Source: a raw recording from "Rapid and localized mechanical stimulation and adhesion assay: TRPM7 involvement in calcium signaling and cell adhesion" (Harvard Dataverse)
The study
The authors vibrate a soft gel beside cultured human umbilical vein endothelial cells (HUVECs) with a glass probe and record intracellular calcium. One series varies the gel coating to change adhesion; another compares TRPM7 siRNA with non-targeting siRNA.

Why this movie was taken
It is one of many recordings in the coating series, not chosen for what it shows. The 20 kPa polyacrylamide gel had 5% of the normal fibronectin and no crosslinker ("FN" in the file name, read as the paper's Low Fn); no siRNA. Left: DIC. Right: same field, YPet/ECFP ratio of the Cameleon calcium sensor (higher = more calcium), log colour scale: blue <=1.5, cyan 2.0, green 2.7, yellow 3.7, red >=5. Brightness follows sensor fluorescence; colour in dim areas is unreliable. 40x widefield, 37 °C, about 0.4 µm per pixel (inferred). The 18 frames are uneven: 0, 30, 60, 90, 120, 226, 231, 236, 241, 248, 255, 261, 269, 278, 308, 338, 368, 398 s. The stimulus (about 207 Hz, brief, probe 6 µm from the cell edge per the paper) fell in the unfilmed gap between frames 5 and 6; probe position is not logged. Fluorescence was smoothed and background-subtracted, without bleach or drift correction.

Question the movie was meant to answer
Does the cell's calcium ratio differ before and after the vibration on this coating, and if so where, when and by how much?

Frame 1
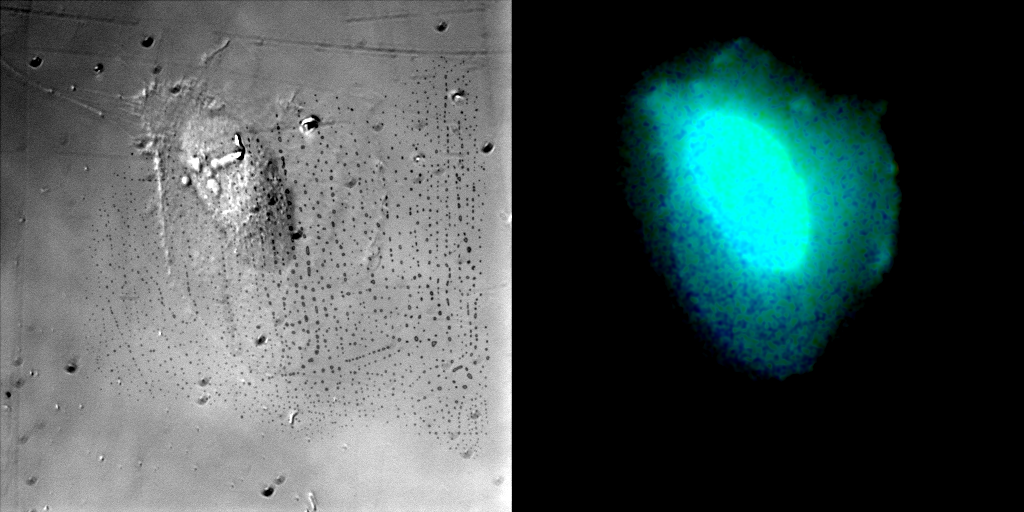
This is a single human endothelial cell, well spread on a soft gel with little fibronectin. Endothelial cells normally line vessels, where they sense force and convert it to calcium signals. Integrins grip the fibronectin and couple it to actin, so gel movement can pull on the membrane and its channels, TRPM7 being the study's candidate. Resting cytosolic calcium is kept near 100 nM by pumps that export it or load it into the ER, so opening channels or releasing the store can raise it quickly. In Cameleon, calcium-bound calmodulin wraps its target peptide and increases energy transfer from ECFP to YPet. The experiment asks whether shaking the gel still evokes calcium when there is little ligand to grip.

The cell now looks quiet. The well-lit centre has a fairly even ratio of about 2.0, with no wave or hot spot, which fits resting calcium. The bright oval matches the raised cell body in DIC and probably reflects cell thickness plus sensor in or around the nucleus, not higher calcium. The thin lamella gives little signal, so its low-ratio speckle and the slightly raised values at one edge are not reliable local calcium differences. One frame cannot show whether this baseline is steady.

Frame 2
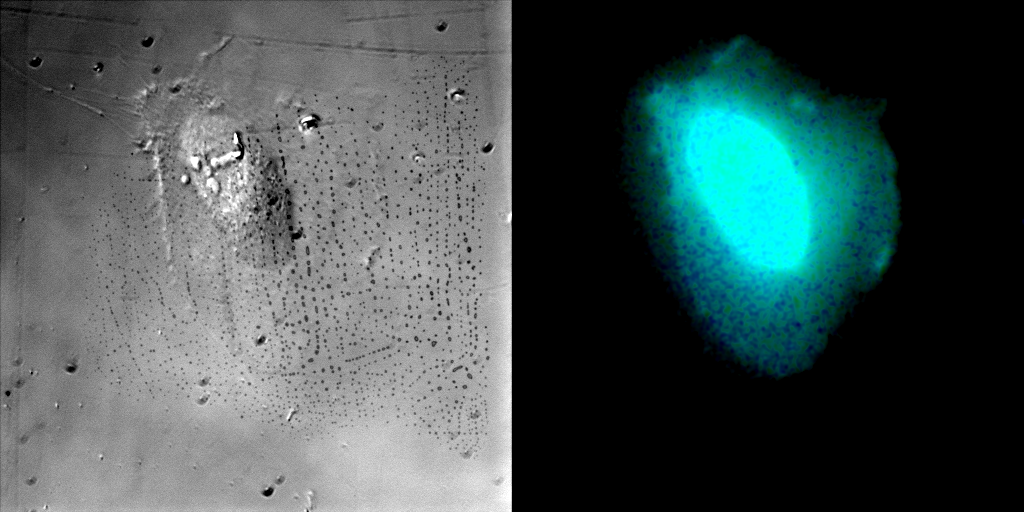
The cell is still at rest, holding its calcium steady over the first baseline interval (about 30 s by the listed acquisition times). The Cameleon ratio over the thick cell body stays within about 1% of its starting value near 2.0, at both ends alike. No wave, spreading rise or local flash appears. A steady ratio means calcium entry and leak from the ER are being balanced by pumping out of the cytosol, although a brief spike between the two frames would be missed.

The uneven ratios along the thin lamella edges shift in both directions between the two samples. This fits the earlier caution that such thin, dim regions are unreliable, though a small local calcium change there cannot be excluded. The cell stays spread and its margin is active: one long side edge may have drawn in by about 1 µm, close to the limit of detection, while a fold at the end of the lamella moves slightly outward. Such small remodelling on sparse fibronectin needs no calcium rise.

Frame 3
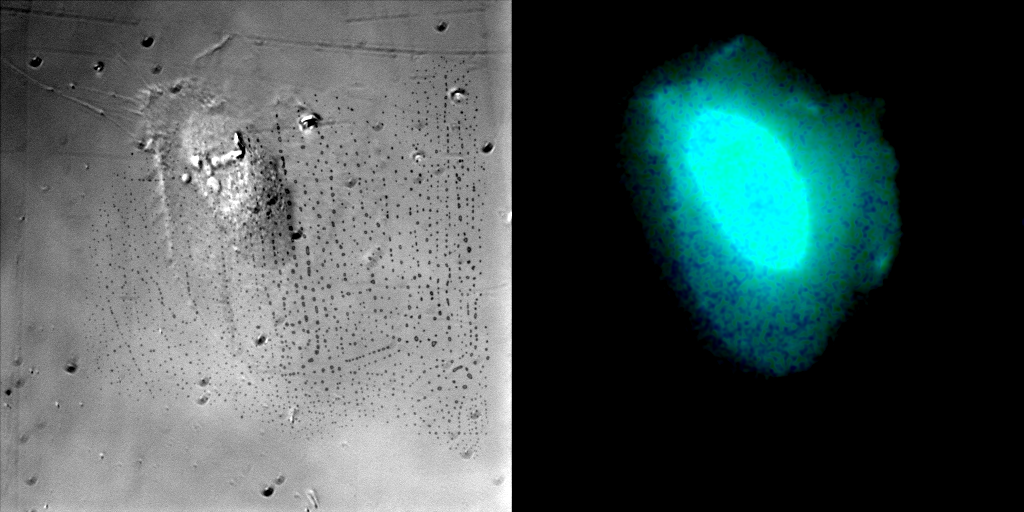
The cell did not visibly change its calcium and is still at rest at the third baseline time point (about 60 s by the listed acquisition times). The Cameleon ratio over the cell body stays near 2.0, the same within about 1% along its length. Three matching samples make a slow baseline rise unlikely, though sampling every 30 s could still miss a short calcium spike.

The cell is already reshaping before any stimulus. One long side edge has now drawn in by about 2 µm, while a fold at the end of the lamella has moved out by a micrometre or more. Along that side the sensor signal dims as the cytoplasm withdraws, but the inner lamella keeps its brightness, so bleaching is not the explanation. Actomyosin contraction against the sparse fibronectin probably pulls this edge in, with no calcium rise to trigger it. A small patch at the far margin stays brighter than its surroundings without a clear rise in ratio, so it is probably a ruffle or fold holding more sensor rather than a site of calcium entry.

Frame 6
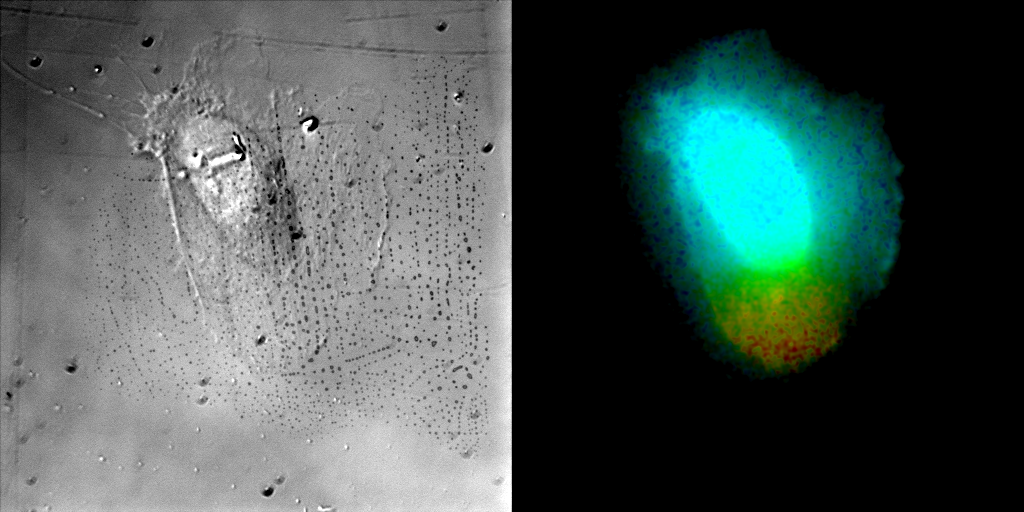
The cell has started a strong but local calcium rise, caught in the first sample after the vibration gap (about 226 s by the listed acquisition times). The baseline stayed near 2.0 through 120 s. Now the Cameleon ratio is about 3-3.5 across the lamella beyond one end of the cell body and about 4 near its margin. It falls to about 2.3-2.6 where this lamella meets the body and stays near 2.0 over the rest. The coherent gradient, about 30 µm long and reaching the brighter body, is far beyond the earlier speckle.

Calcium probably entered or was released first at this end. In earlier vibration work on HUVECs, chelating external calcium abolished most responses, and emptying the ER or blocking phospholipase C left mainly local rises near the probe (PMC3203865). Entry through stretch-activated channels is therefore a likely start, with ER release normally spreading it further. One frame cannot separate a travelling wave from a confined rise, show that the probe was nearest here, or exclude a spontaneous event.

The long side edge, already about 3-4 µm inward by 120 s, has drawn in a further 2-5 µm and straightened, as if under tension. Focus also changed in the gap, but the edge of the sensor-filled cytoplasm shifts the same way.

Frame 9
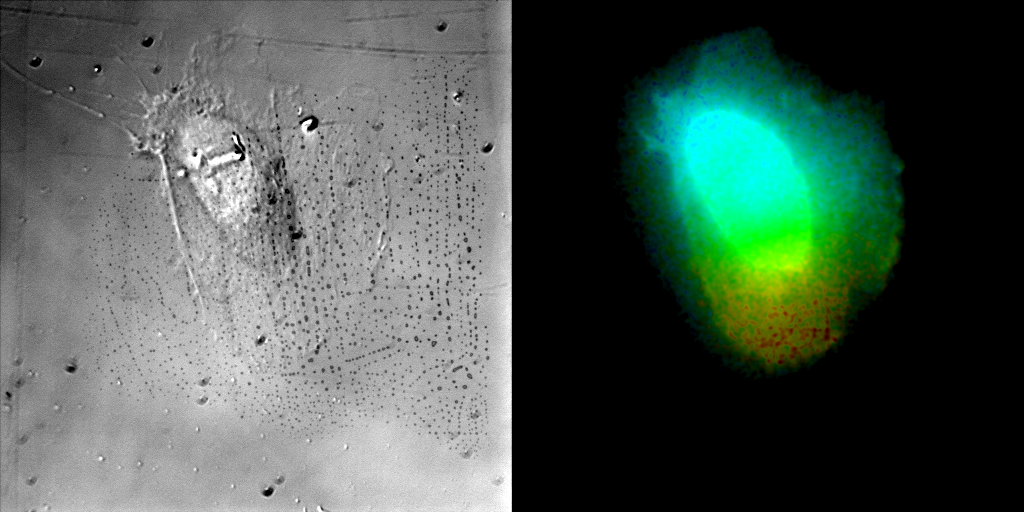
The cell's calcium rise is growing and spreading inward for the first 10 s after filming resumes, then begins to fall back (226 to 241 s by the listed acquisition times). In the first 5 s the front, taken at a ratio of 2.5, moves about 15 µm into the cell body, roughly 3 µm/s. It gains only about 6 µm more by 236 s. The near end of the body climbs from about 2.3 to 3.7, and the flanking lamella to about 2.5-2.9. By 241 s the front has retreated about 4 µm, the near end has eased to about 3.1, and the far end of the body has hardly changed.

The outer source lamella stays near 4 until 236 s while the rest of that end fills, and the ratio increase averaged over the cell more than doubles. Entry or release therefore probably outlasted the vibration by about 10 s, and only at 241 s does the source itself start to fall, to about 3.6-3.9. The slowing, fading front fits buffered diffusion from a local source with pumps removing calcium on the way. An abortive calcium wave, in which IP3-receptor release fails to sustain itself, is an alternative (such waves are described in PMC4300085). There is no sign of regeneration across the cell. The cell remains spread while its source-side margin begins to draw in slightly.

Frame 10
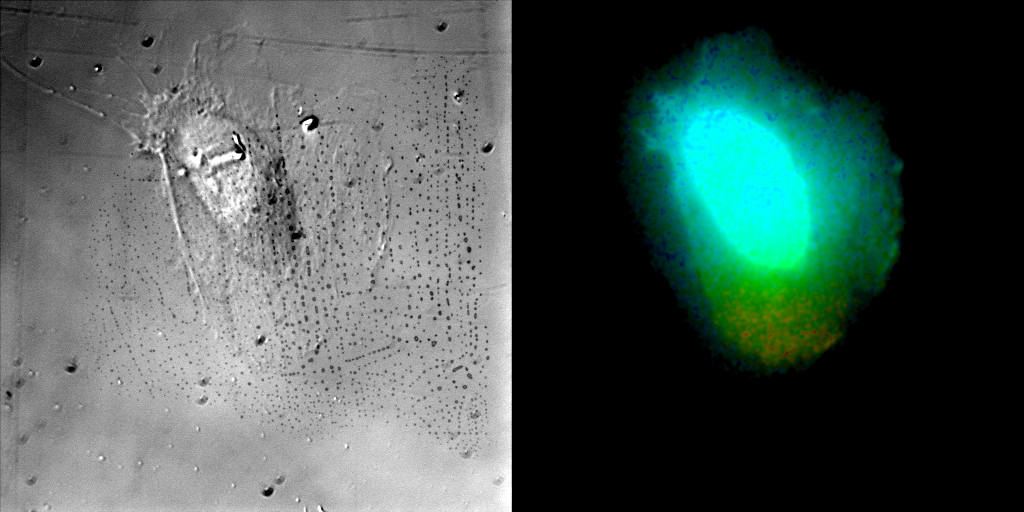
The cell is now clearing the calcium, and the rise is shrinking back toward where it began, over about 7 s (241 to 248 s by the listed acquisition times). The end of the cell body nearest the source falls from about 3.1 to 2.3, while the source lamella drops from about 3.5-3.9 to 2.8-3.4, with its highest values near the outer margin. The flanking lamella eases too, and the front has retreated by about 20 µm to the end of the body.

Spreading alone would raise calcium elsewhere as the source fell. Here it falls nearly everywhere, and the average excess halves, so removal now outpaces supply. Plasma-membrane pumps and SERCA uptake into the ER probably do this. The lingering high at the margin could reflect weak continued entry, or simply the higher starting level, but that lamella is dim.

This further weakens the case for a regenerative, cell-wide wave. The cell remains spread through this recovery, with only a slight inward shift of the source-side margin.

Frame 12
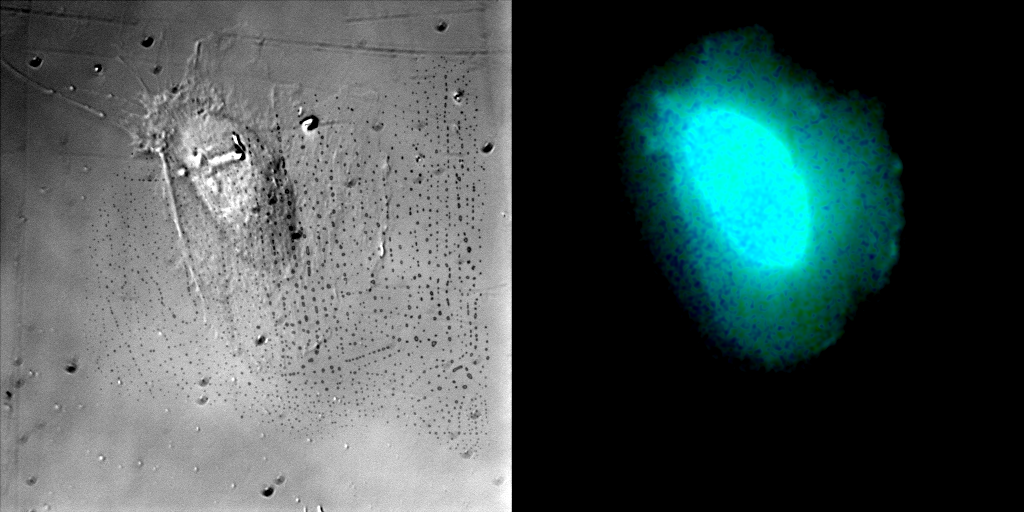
The cell has almost finished clearing its calcium, returning close to rest over about 13 s (248 to 261 s by the listed acquisition times). Recovery proceeds outward: the near end of the cell body is at about 2.1 by 255 s, while the source lamella is still about 2.3-2.8 and highest toward its margin. By 261 s that lamella has fallen to roughly 2.0-2.1, with a residue of about 2.2-2.3 on one side, and the body is level with its baseline.

The collapse of the gradient suggests that entry or release at the source has largely stopped, leaving pumps to finish removal. Any lingering entry at the margin must now be weak. Calcium disappearing last where it rose first fits a local source better than a wave sweeping past.

With calcium nearly back to rest, the source-side margin lies about 3 µm inside its 120 s position and its outer band holds about a third less sensor signal. The cell has therefore thinned or drawn in this edge across the gap and the transient. Most of the cell remains spread, so recovery does not reflect detachment. Calcium-activated myosin contraction could contribute, but another edge was already retracting at resting calcium.

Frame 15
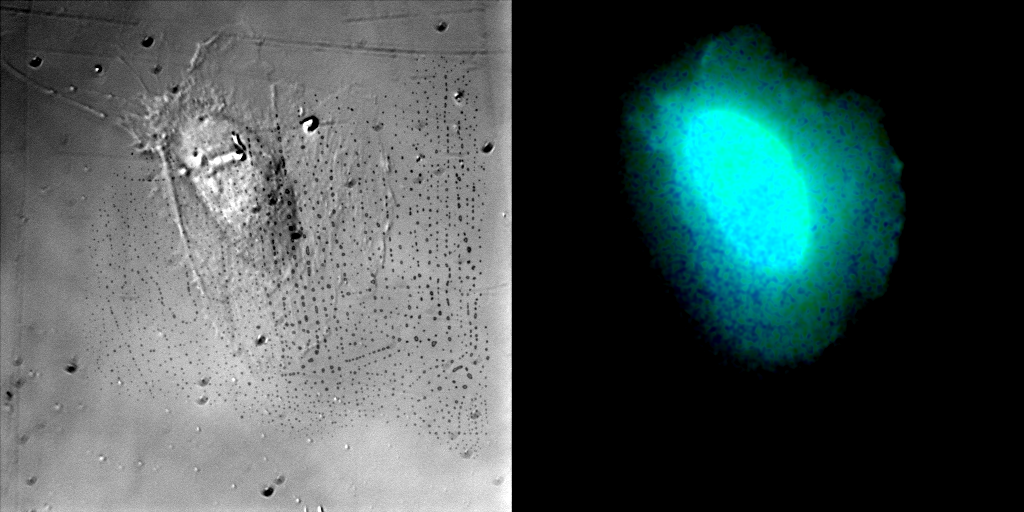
The cell has finished clearing its calcium and stayed at rest for about 47 s (261 to 308 s by the listed acquisition times). The faint residue in the source lamella is close to the noise by about 269 s, and no second rise or oscillation follows, so entry or release has not visibly restarted. The single transient therefore lasted under a minute from when it was first caught, although sampling is now sparse again.

By 308 s the source lamella reads about 1.95 on one side and 2.1 on the other, and the near end of the cell body is only 1-2% below baseline. Differences this small, in opposite directions, do not show a pump-driven undershoot; uneven background, focus or slight misalignment of the two channels could produce them.

The cell remains spread, its source-side margin has stopped drawing in appreciably, and its membrane stays active. A fold at the margin away from the source has extended into a curved ruffle, without a clear ratio rise. Nothing here links this ruffle to the calcium transient.

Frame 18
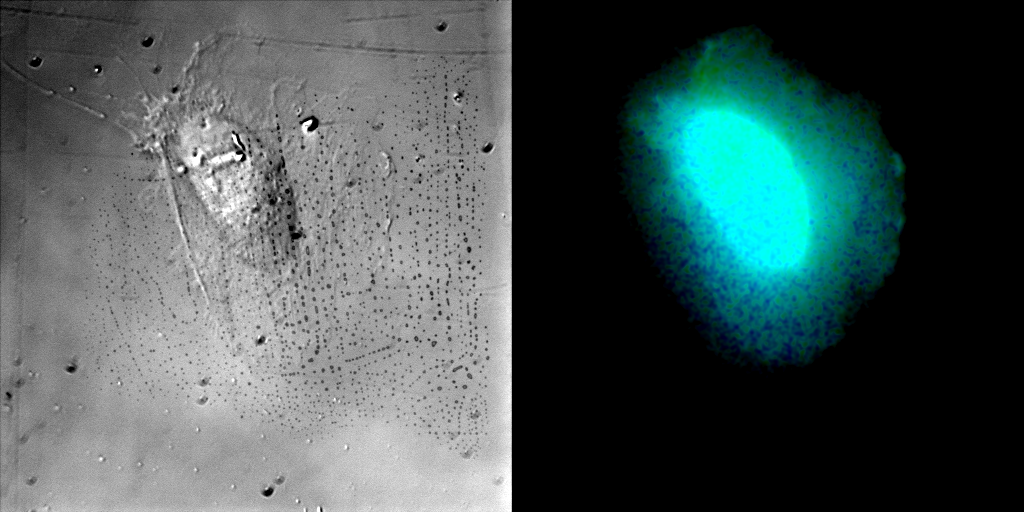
The cell remains at rest, holding its calcium near the pre-stimulus level for another 90 s (308 to 398 s by the listed acquisition times). The Cameleon ratio over the cell body stays within about 2% of baseline, and the former source lamella does not rise again, so the cell shows no sustained entry or slow oscillation, though 30 s sampling could miss brief spikes.

The source lamella and near end of the body read at most a few percent low, and the body has evened out by the last sample, so there is little case for a pump-driven undershoot. In the last frame only, the lamella at the opposite end averages about 2.2, locally up to about 2.35, beside a shifting membrane fold. This exceeds the earlier scatter there and could be a small local calcium rise, but the area is dim and movement between channel exposures could mimic it.

The cell stays spread while its ruffles keep remodelling and its long side edge creeps slightly further in. It therefore made one local, reversible calcium transient on sparse fibronectin. The timing fits a vibration response, but this movie cannot prove the cause or identify the channel.

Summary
This endothelial cell keeps cytosolic calcium low with pumps and buffers, while channel entry or ER release can raise it quickly. It grips a soft gel through integrins on sparse fibronectin. From 0 to 120 s its Cameleon ratio stayed near 2.0, although one long side edge was already drawing in by 3-4 µm. In the first sample after the unfilmed gap (226 s), calcium was high in the lamella beyond one end of the cell body, at about 3-4. The rise pushed about 15 µm into the body by 231 s and 6 µm more by 236 s, when the ratio increase averaged over the cell peaked. Supply therefore probably outlasted the vibration by about 10 s. The rise never crossed the cell at full strength, which fits local entry or release spreading by buffered diffusion, or an abortive wave. Removal then outpaced supply: the body was almost recovered by 255 s, the source lamella nearly back by 261 s, and its residue close to noise by about 269 s. The cell stayed near rest to 398 s, apart from one doubtful local rise at the opposite end. It remained spread, but with its source-side margin a few micrometres inward.

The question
Yes, the ratio differs, but the movie answers only partly. Calcium rose locally from about 2.0 (0-120 s) to about 4 in one lamella at 226-236 s, roughly a doubling in ratio, not in concentration. Averaged over thirds of the cell, the source third went from 1.98 to 3.6, the middle to 2.5, and the far third only to 2.1. By the criterion of an earlier HUVEC vibration study (far rise under half the near rise) this is a local response, seen there in 20% of untreated cells (PMC3203865). The 236 s frame (labelled 164 s) shows the peak spread, and 261 s (labelled 258 s) shows near-complete recovery. The onset lies in the gap, and source values are approximate because that lamella is dim. Two other vibrated cells on this coating showed no clear rise, while one fully coated cell made a similar local transient, so the response varies between cells. With no logged probe position or unstimulated control, these few cells cannot establish vibration as the cause, the channel, or the effect of coating.

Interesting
1. A steep calcium gradient ran through the thick cell body, yet the cell did not turn it into a global rise. ER release may have been too weak to carry it, since emptying the ER or blocking phospholipase C also leaves local responses (PMC3203865). The gradient is clear, the cause a guess. The nucleus cannot be picked out here, so whether it shared the gradient is unknown. ER and nucleus-targeted sensors would test both.

2. The source-side margin ends about 4-6 µm inward of its start, mostly across the gap and transient, while a fold at the opposite end moved out about 3-4 µm, much of it before 120 s. The cell may be slowly repolarising away from the source. I am fairly sure of the shift, because fixed debris did not move, but not of its cause. Membrane-marker tracking with sham vibration and calcium chelation would test this.

3. The long ridge beside the cell body coincides with a sharp step in sensor signal, so it is a side edge of the cell. It drew in by roughly 5-10 µm in its lower part, about half of that before 120 s, and straightened across the gap as if under tension. Calcium cannot have started this retraction, though the stimulus may have advanced it. Live actin imaging and traction-force microscopy, with and without myosin inhibition, would test it.

